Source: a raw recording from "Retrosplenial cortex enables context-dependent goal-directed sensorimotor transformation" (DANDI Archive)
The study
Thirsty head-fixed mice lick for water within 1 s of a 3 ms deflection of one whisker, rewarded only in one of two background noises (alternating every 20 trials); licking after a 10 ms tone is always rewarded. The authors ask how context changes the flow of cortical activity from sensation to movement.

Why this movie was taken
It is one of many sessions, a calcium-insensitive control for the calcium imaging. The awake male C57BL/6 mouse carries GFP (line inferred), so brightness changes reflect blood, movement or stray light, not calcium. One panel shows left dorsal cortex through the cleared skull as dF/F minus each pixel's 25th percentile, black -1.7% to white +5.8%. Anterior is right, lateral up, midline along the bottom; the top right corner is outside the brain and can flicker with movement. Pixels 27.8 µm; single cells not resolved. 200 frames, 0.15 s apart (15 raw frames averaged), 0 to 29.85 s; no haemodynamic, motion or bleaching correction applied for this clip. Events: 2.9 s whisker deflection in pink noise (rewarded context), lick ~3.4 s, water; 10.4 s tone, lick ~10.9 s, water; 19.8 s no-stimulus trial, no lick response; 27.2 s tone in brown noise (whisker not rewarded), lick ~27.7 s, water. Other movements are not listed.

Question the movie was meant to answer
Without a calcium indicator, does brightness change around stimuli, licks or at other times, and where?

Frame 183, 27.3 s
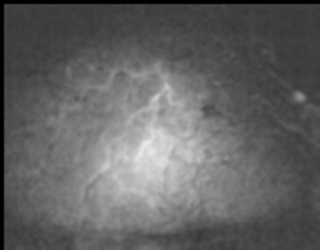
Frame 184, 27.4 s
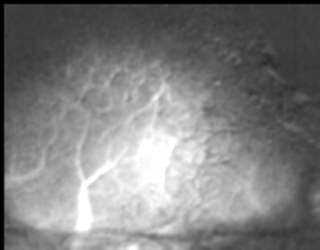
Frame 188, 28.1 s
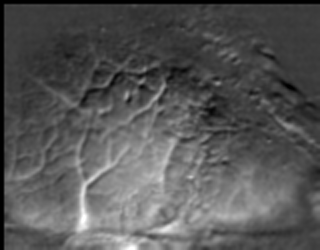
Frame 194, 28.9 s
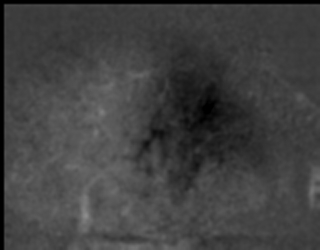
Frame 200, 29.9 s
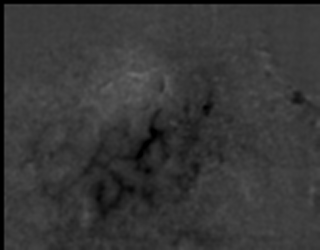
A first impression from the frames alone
Medial arterial branches go dark while the lateral arcade of the same tree stays bright. From 17.9 to 27.3 s the lateral arcade, trunk and medial branches form one continuous bright tree. At 28.9-29.9 s the medial branches become thick, dark, looping lines, but a short lateral arcade is still faintly bright. Dark lines fit dilated arteries, because haemoglobin absorbs GFP excitation and emission (established). Inference: dilation is specific to a segment, or starts in branches near active tissue and has not yet spread upstream. Vessel edges are weak at 29.9 s, but a small shift cannot be excluded, and at 0 s the trunk itself looked dark.

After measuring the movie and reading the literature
Artery branches darken after licks; bright arcade unproven
After a mouse licked, the medial branches of a brain-surface artery darkened strongly and the trunk feeding them dimmed less, but the stretch that seemed to stay bright shows its bright line beside the vessel, as tissue movement would leave, so whether it was really spared cannot be told.

Two tests the claim needs could not be run: registration of raw frames and measurement of vessel diameter. What follows rests on the dF/F picture.

The reader saw medial branches of a pial arterial tree go dark after the third lick while the lateral arcade stayed bright, and proposed segment-specific dilation or dilation not yet spread upstream.

The dark medial branches are real. They lie on the tree that was bright at rest, their profile inverts about the same centreline (+0.46 to -0.61), and motion regression leaves them unchanged. Light absorption by blood in widened arteries is the expected cause; widening is inferred.

The bright arcade is not shown. At rest it is one bright peak. At the end its ridge is slightly dark and a bright line lies about 110 µm medial, a dark/bright pair that also occurs at frames 1, 3, 40 and 87-88 and reverses in movement frame 30. A shifted vessel makes that pair in a baseline-subtracted picture, so processing plus movement can produce this half of the finding. The 25th-percentile baseline also makes 'bright' and 'dark' relative, and clipping hides the central branch at frames 196-198.

After motion regression the trunk, on the same supply path, fell by about 1.3 resting units, central by at least 1.8 and posteromedial by 2.3. In mouse PB201 the trunk fell in 4 of 4 licks and distal segments fell more than trunk or arcade in 4 of 4, with both fits. In a second mouse distal ridges also darkened more than the trunk, in 2 of 2 episodes, one of them partly clipped and used to pick pixels. Trunk and central reach half-fall within one frame (28.24-28.35 and 28.33 s), against a wave still to arrive.

Against my reading: the arcade's own fall (0.95) happens at the jolt, not with the slow decline, so it may be leaked movement; local fits leave it positive and global fits negative. In the same-mouse session the arcade was already dark before the lick and did not darken further in the local fit. I therefore do not claim the arcade dimmed with the rest, only that its brightness is unproven. That session's opposite pattern before the lick, arcade dark and medial branches bright, suggests segments can differ.

The source paper mentions GFP mice only as lacking sensory-evoked patterns. Pial dilation decaying with distance from activity is published, as are retrograde spread and GFP darkening by vessels. What is left is an ordinary graded response seen after licks, one tree closely measured.

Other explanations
(a) Arcade truly unaffected while medial branches darken: FOR, positive residual in local fits, no slow decline after the jolt, and no local-fit darkening in rec_16214423. AGAINST, global fits put it below baseline, its bright line is off the ridge, and the trunk, part of the same path, falls. ~20%. 
(b) Retrograde dilation not yet spread upstream: AGAINST, trunk half-fall (28.24-28.35 s) is not later than central (28.33 s) or posteromedial (28.53 s). A spread at ~4 mm/s over this ~2-3 mm tree (~0.5-0.75 s) should have shown; the arcade cannot be dated and the clip ends 2.65 s after the tone. ~5%. 
(c) Medial darkening is a displacement edge: AGAINST, single-peaked, centred ridges, and coefficient -1.35 with motion terms against -1.39 without. <5%. 
(d) Display clipping: AGAINST, little or none at 194 and 200. <2%. 
(e) Arcade is a vein: AGAINST, continuous with the tree and dark together with the trunk in rec_16214423. ~5%, no angiography.

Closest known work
Nearest: PMC12337775 (opened at passages): awake mice, visual stimuli; pial artery dilation is strongest near activity and decays gradually over >1 mm, ~4 mm/s with optogenetic activation. Same: amplitude falls with distance along surface arteries. Differs: two-photon diameters and intrinsic imaging, no licking, no GFP. Left as new: only that the gradient is seen after licks in GFP brightness. 
PMC7481125 (opened at passages): awake mice, whisker stimulation; retrograde pial dilation at 1.15 mm/s. Same: branch and upstream artery both respond. Differs: a delay was measured; none resolved here. 
PMC12119086 (opened at passages): vessel cross-section correlates inversely with GFP brightness in behaving mice; movement and tissue deformation discussed as separate artefacts. Same: optical mechanism and confound. Differs: no arterial-tree analysis. 
Abstracts only, not opened: PMC8270975, PMC11931294, PMC7556878.

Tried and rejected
Whole-field correlation with the resting tree: mixes motion and blood. Fits without motion terms: contaminated by couplets. Arcade final sign and arcade fall as evidence of blood filling: rejected, because fits disagree and the fall coincides with the jolt. Central time course at frames 196-198: clipped. My earlier statement that the whole tree including the arcade goes dark after the lick in rec_16214423: withdrawn, the arcade was dark beforehand. First regression script failed; a check output was truncated, so checks repeated the needed parts. Searches 26-28 and 31-32 gave nothing closer.

